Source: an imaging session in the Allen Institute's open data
# A shift of gaze rewrites layer 4 but largely spares the large cells just below it

A head-fixed mouse watching the same film thirty times does not see the same film thirty times. About once a minute its eye jumps, and the picture lands on a different part of the retina. In this recording from primary visual cortex, that small accident separated two populations of neurons lying a few cell bodies apart. When gaze differed by about 8°, the small cells of layer 4 kept only a third of their repeatable response to the film. The large cells at the top of layer 5 kept more than four fifths.

The two populations differed in other ways too. About a hundred layer 5 cells identified a photograph roughly as well as nine hundred layer 4 cells did. And in the resting animal, a screen full of moving stripes briefly made most layer 4 cells quieter. All of this comes from one hour in one mouse.

## The tissue and the experiment

Layer 4 is the main recipient of visual input from the thalamus. Layer 5 gathers input from the layers above and sends output to other cortical areas and to structures below the cortex. This session, from the Allen Institute's V1 Deep Dive, happened to straddle the two.

The mouse was a four-month-old male whose excitatory neurons made the calcium indicator GCaMP6s. Six planes, 338 to 418 µm deep and about 400 µm wide, were each imaged six times a second. The mouse had no task. It saw drifting gratings, either full-screen or in a small patch, along with flashed squares, a 30-second film and five minutes of grey screen. It also saw photographs at about three per second, both a set of 118 and a repeating loop of 12. It ran for a quarter of the time, mostly during gratings, and sat almost still through the film and the grey screen.

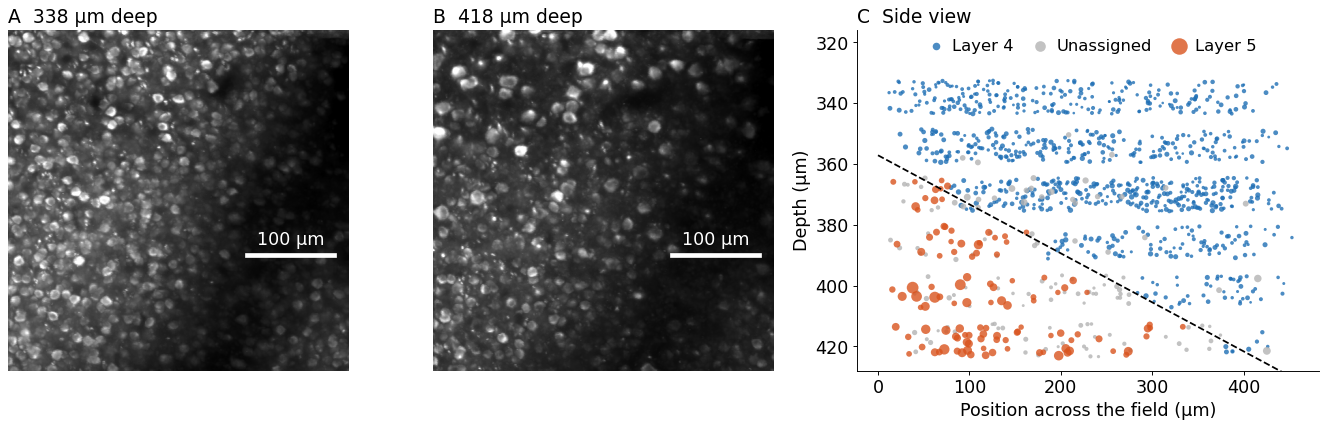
Small, crowded cell bodies fill the top plane (A). Larger, sparser ones enter from one edge of the deeper planes (B), marking a border tilted by about 9° (C, where bigger dots are bigger cells). Many neurons showed up in several planes, and 2,184 outlines reduced to 1,152 distinct cells. I call the 915 small cells above the border layer 4, and the 111 large cells below it layer 5. Their typical diameters were 11 and 15 µm. The other 126 fitted neither description. These names rest on size and position alone, without a molecular marker.

The large cells gave cleaner signals and sat on one side of the field. Either fact could imitate a difference between layers. So they are also compared with 111 "matched" layer 4 cells, which lay roughly above them and had similar signal quality.

## 1. Tolerance to gaze appears within about 70 µm

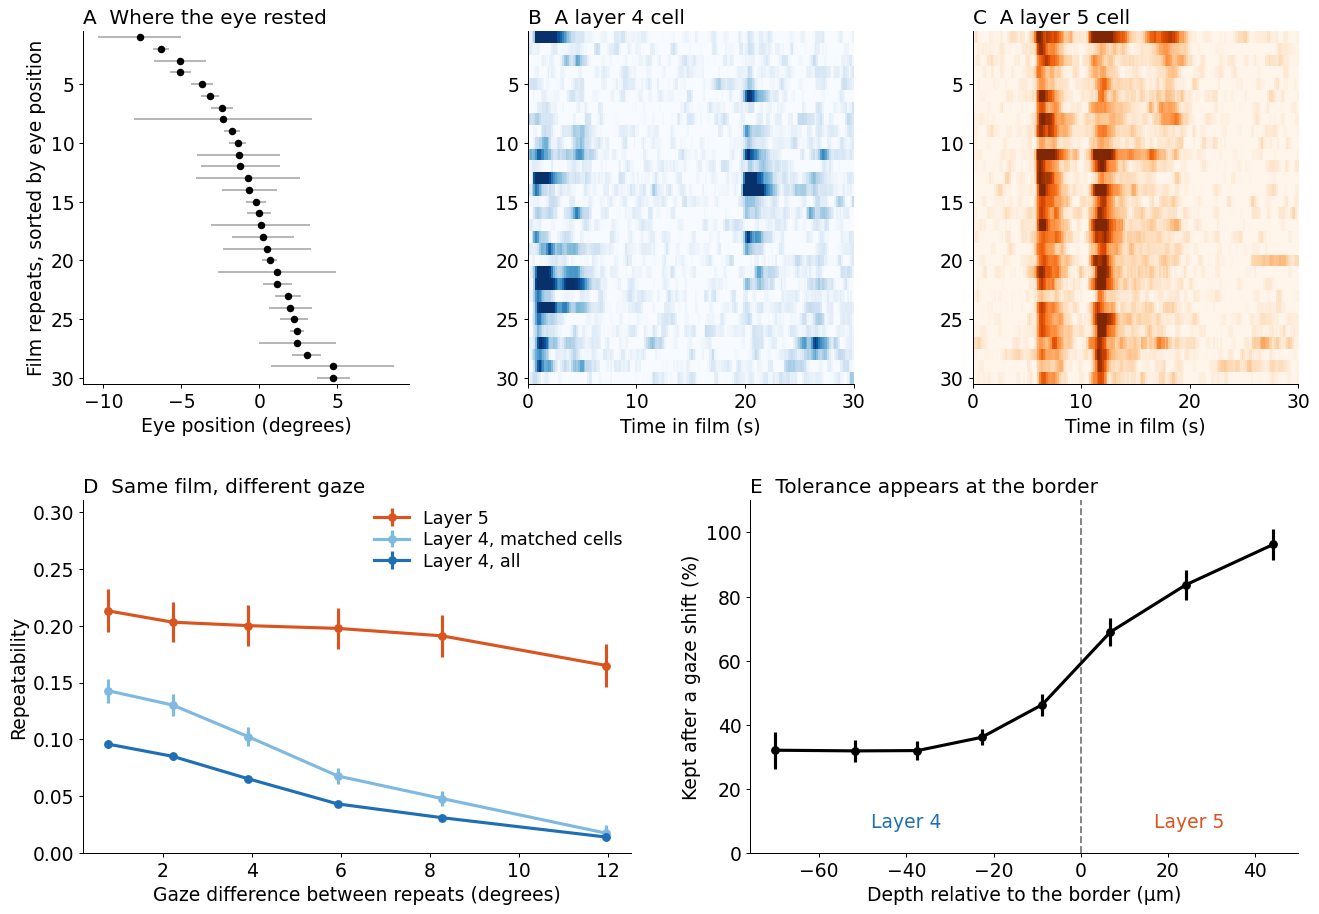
During 15 minutes of film the eye made 19 jumps, typically of 9°, and drifted slowly between them. Its positions spanned about 15° horizontally (A). Panels B and C show two cells chosen as clear examples, with darker colour for more activity. The layer 4 cell answers an event 20 seconds into the film only when the eye is near the middle of its range. The layer 5 cell answers its two events wherever the eye is.

The populations behaved the same way (D). Repeatability here is how closely a cell's second-by-second activity agrees between two showings, on a scale like a correlation. With gaze agreeing to within 1.5°, it averaged 0.096 in layer 4 and 0.213 in layer 5. With gaze more than 5° apart, 8° on average, it was 0.033 and 0.189. Layer 4 thus kept 35% (95% interval 28 to 43%) and layer 5 kept 89% (75 to 105%). A stricter measure that discounts response size gave 33% and 81%.

The change followed the anatomical border (E). Cells 40 to 70 µm above it kept 32%, and cells about 20 µm above it kept 36%. Those just below it kept 69%, and those about 45 µm below kept 96%.

Signal quality did not explain this, since the matched layer 4 cells kept only 36%. Nor did arousal, since showings with equal pupil size gave 33% and 89%. Time mattered little. With gaze held equal, layer 4 kept 87% of its repeatability across two blocks half an hour apart. Layer 5 was not simply following a few screen-wide events either: without its three strongest shared response patterns, it still kept 82%.

Layer 4 cells did not fall into disorder when the eye moved. They were about as repeatable at either end of the eye's range as in the middle, provided the eye returned to the same place. Their joint activity even predicted the average eye position of held-out showings, with a correlation of 0.68. The probable reason is that each cell reports a small piece of the retinal image, and that piece had changed. Some of what would pass for noise in layer 4 is then accurate reporting of a displaced picture.

The difference extended to photographs, where layer 5 kept 63% and layer 4 kept 23% in the resting mouse. Gratings were a poor test, because the eye strayed mainly during rest, when responses were weaker anyway. With full-screen gratings both layers kept about 60%, but about 80% among running trials alone. With the patch, layer 5 kept 46% and layer 4 kept 38%, perhaps because gaze shifts carry a cell's view off the patch.

## 2. Layer 5 cells pool over space but still move with the eye

A neuron could withstand eye movements by shifting its receptive field, the region it responds to, so as to cancel them. These cells did not. The fields mapped with flashed squares slid across the screen with the eye, about equally in the two layers. That slide also calibrates the eye angles given here.

Instead, layer 5 cells cared less about exact position. Fields could be mapped in 267 layer 4 cells and 48 layer 5 cells. In layer 4, 70% were as small as the roughly 9° squares could resolve. In layer 5 only 21% were, although most were just several degrees wider.

Gratings gave independent evidence. A cell that cares where each stripe lies pulses as the stripes pass, here once a second. A cell that pools over positions responds steadily. Among strongly driven cells, the pulsing exceeded the steady response in 74% of 304 layer 4 cells and 19% of 47 layer 5 cells. The matched layer 4 cells came to 55%. Calcium signals decayed a little more slowly in the large cells, which would blur pulses, but the gap persisted among cells with similarly slow decay.

Both properties went with tolerance to gaze. Cells that pulsed more kept less of their film response (rank correlation −0.43), and cells with wider fields kept more (+0.39). Much of this reflects the difference between the layers, as both links were weak within layer 4.

This resembles Hubel and Wiesel's distinction between simple and complex cells. Electrode recordings in mice have also found mostly simple cells in layer 4, and larger, less linear fields in layer 5 (Niell and Stryker, 2008). The likely mechanism is that each large cell sums many inputs with similar preferences at slightly different positions. The resemblance is incomplete, because only 12% of mapped layer 5 cells answered both bright and dark squares at their best location. The recording does not show whether the pooled inputs come from layer 4, the upper layers or the thalamus.

## 3. Cell for cell, layer 5 says more about natural scenes

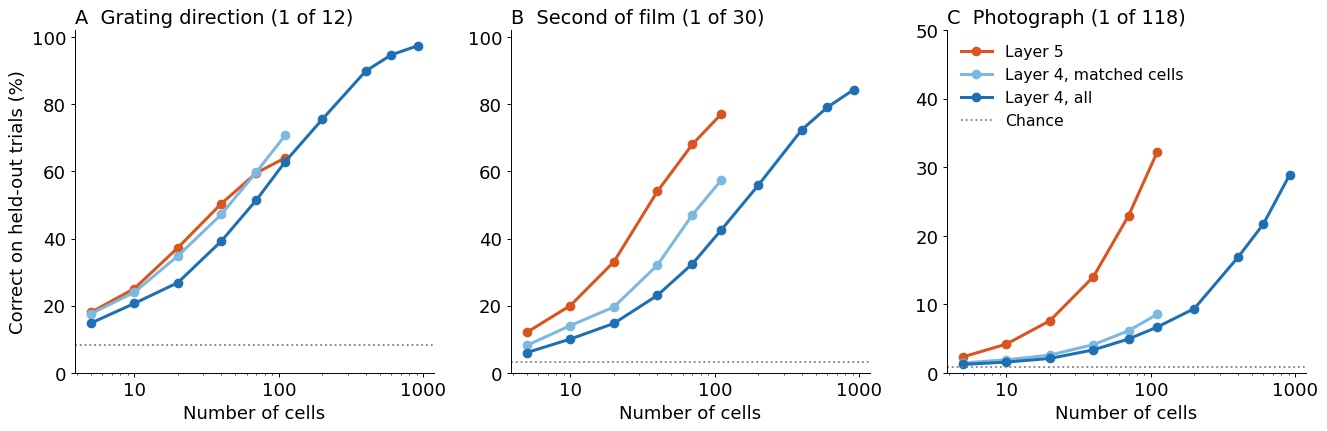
For gratings, layer 5 had no advantage. Grating tuning was present in 69% of layer 4 cells and 79% of layer 5 cells. The 111 layer 5 cells identified which of 12 directions was showing on 64% of held-out trials, and the matched layer 4 cells on 71% (A). Four hundred layer 4 cells reached 90%, and the whole layer reached 97%.

For the film, layer 5 pulled ahead (B). Its 111 cells identified the current second, out of 30, on 77% of occasions. The matched cells managed 57%, and it took about 600 randomly chosen layer 4 cells to draw level.

For photographs the gap was widest (C). Reliable preferences among the 118 pictures appeared in 63% of layer 5 cells, 17% of layer 4 cells and 24% of the matched cells. From a third of a second of activity, layer 5 named the picture 32% of the time, where chance is 0.8%. The matched cells scored 9%, and the whole of layer 4 scored 29%, or less with other estimates of its activity. Part of this reflects lingering responses to the preceding picture. When the order of pictures changed, layer 5 scored 23% and the whole of layer 4 scored 21%.

Tolerance to gaze probably supplies some of the advantage. Across four showings with differing gaze, layer 5 led the whole of layer 4, 21% to 13%. Across four with similar gaze, it trailed, 25% to 29%. But gaze cannot supply all of it. During the 12-picture loop the eye stayed within about 2°, and layer 5 still beat the matched cells, 68% to 37%. My guess is that a pooling cell finds something it likes in many pictures, whereas a layer 4 cell needs the right edge in the right place. Calcium imaging also favours cells that fire bursts, so layer 4 may hold information in single spikes that went unseen.

## 4. At rest, vision adds activity to layer 5 and can subtract it from layer 4

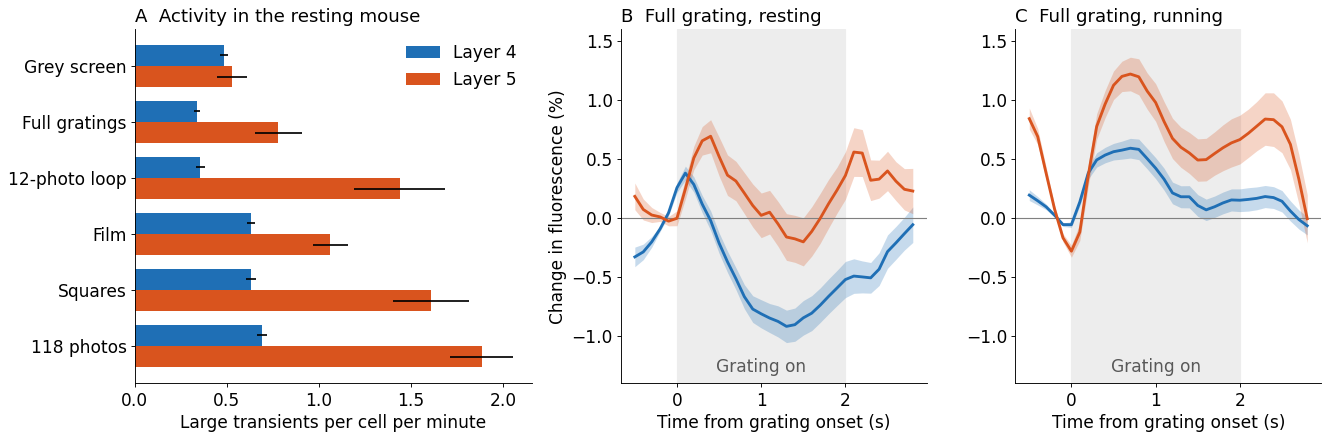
On the grey screen, layer 4 produced 0.48 large calcium transients per cell per minute, and layer 5 produced 0.53 (A). These transients probably mark bursts, so they are not firing rates. They are also easier to see in clean signals, and the matched layer 4 cells produced about 1.7 times as many as layer 5. Visual stimuli raised the layer 5 rate to between 0.8 and 1.9, while layer 4 stayed between 0.34 and 0.69.

The photograph loop, which directly followed the grey screen, lifted layer 5 to 1.44. A minority drove that rise: 24% of layer 5 cells gained more than one transient per minute, against 6% of layer 4 cells. Layer 4 fell to 0.36, but half or more of that fall went with a wider pupil, a sign of arousal. The pupil was wider still during full-screen gratings.

Those gratings, however, also subtracted activity trial by trial (B). In the resting mouse, average layer 4 fluorescence climbed during the grey gap, turned downward within a few tenths of a second of grating onset, and reached a trough at 1.3 seconds. During the dip, 70% of the cells were less active than in the gap. The dip appeared in both grating blocks, in the matched cells, and whether or not the glow of surrounding tissue was subtracted. Layer 5 dipped little. Yet on those same resting trials, layer 4 identified the direction 97% of the time.

Layer 4 therefore signalled the grating through which cells were active, while its total activity fell. One possible cause is inhibition, recruited by a large stimulus, that holds down all but the best-driven cells. Another is that the grating interrupts the input behind spontaneous activity. Neither was recorded. The low grey-screen activity of layer 5 is also a surprise, because electrodes usually find high spontaneous rates there. Steady single spikes could be invisible in this recording.

## 5. Running amplifies visual responses in both layers, but quiet arousal does not

When the mouse ran, typically at 44 cm/s, the dip in layer 4 disappeared (C above). This was partly because the background had dropped. During 45 seconds of running through longer grey pauses, both layers produced only about a fifth of their resting rate of transients.

Responses to each cell's best full-screen grating grew 1.5-fold in layer 4 and 1.6-fold in layer 5. Responses to the patch grew 2.0-fold and 2.1-fold. The gain survived when only trials with similar gaze were compared. But the mouse ran mostly early in each block, and allowing for that reduced the full-screen gain to about 1.3. Running cannot be separated from arousal, since the pupil was about 1.4 times wider on running trials.

Such gain is well known, and its circuit basis in inhibitory cells remains debated (Pakan and colleagues, 2016). Running is also reported to weaken the suppression caused by large stimuli (Ayaz and colleagues, 2013). The greater boost to the patch goes against that, but it appeared mainly in the late blocks.

Running was harder to read from these cells than the stimulus was. In held-out grating blocks, 111 cells from either layer told running from rest about 65% of the time, where chance is 50%. All of layer 4 reached 81%.

Arousal without running acted differently. On the grey screen, layer 4 became quieter as the pupil widened (correlation −0.36, beyond any time-shifted control). Layer 5 did not (+0.12). A plausible explanation is that drowsy layer 4 receives shared surges of input which arousal interrupts. The relation depended on context, however. At rest it was weak during the film and absent during the 118 photographs.

## 6. Geography explains part of a layer difference in size preference

Among cells tuned to gratings, 63% in layer 4 responded more to the patch than to the full screen, against 39% in layer 5. It is tempting to conclude that layer 5 escapes suppression from the surround.

But the cortex holds a map of visual space, and the tilted border placed the layer 5 cells at one side of it. Their fields lay about 11° from those of the average layer 4 cell, away from the centre of the patch. Position mattered greatly. Layer 4 cells with fields within 10° of the patch's centre, horizontally, typically responded 2.2 times more to the patch than to the full screen. Cells farther out responded about equally to both.

Position did not explain everything. Of the layer 4 cells directly above the layer 5 cells, roughly 45 to 60% preferred the patch, depending on the measure. Among cells with mapped fields, about two thirds of the layer difference remained after allowing for where each field lay. Surround suppression is thus strong in this layer 4 and probably weaker in layer 5, as might be expected of cells that pool over more space. Only 14 mapped layer 5 cells had fields near the patch's centre, so the size of the difference is uncertain.

## 7. Neighbours share little, with or without a stimulus

Adjacent layer 4 cells were no more alike in preferred orientation than distant ones. Preferences differed by 43 to 45° at every separation from 20 to 500 µm, and a random arrangement gives 45°. Their film responses were only faintly similar, with correlations of about 0.02 at 20 to 40 µm and 0.01 beyond 300 µm. That slight gradient probably comes from neighbours viewing overlapping parts of the screen.

On the grey screen, layer 4 cells rose and fell together weakly but over the whole field. With the glow of surrounding tissue removed, pairs correlated at 0.024 when close and 0.017 when far apart. Layer 5 cells were more independent still, at 0.008.

This spontaneous activity bore a faint trace of the visual responses. The 1% of layer 4 pairs with the most similar film responses correlated at about 0.03 on the grey screen, against 0.019 for pairs in general. The ten strongest spontaneous patterns accounted for 5 to 7% of the repeatable film response, about twice as much as scrambled patterns. In layer 5 they did little better than scrambled ones. A weak bias of this kind would be expected if similarly tuned cells share inputs or connect to each other. Five minutes of noisy signal will understate it, but these data give little sign that the resting circuit rehearses the patterns the film later evoked.

## What the border may be for

In this mouse, the bottom of layer 4 held a sparse account of the retinal image, precise enough that a few degrees of eye movement changed which cells responded. A few tens of micrometres deeper, a much smaller population gave an account of natural scenes that largely outlasted those movements. My guess is that this suits an output layer, whose distant targets receive relatively few axons and need a message that holds still. Testing that would take imposed image shifts, identified projection types and more animals. The present result covers only the uppermost 60 µm or so of layer 5.

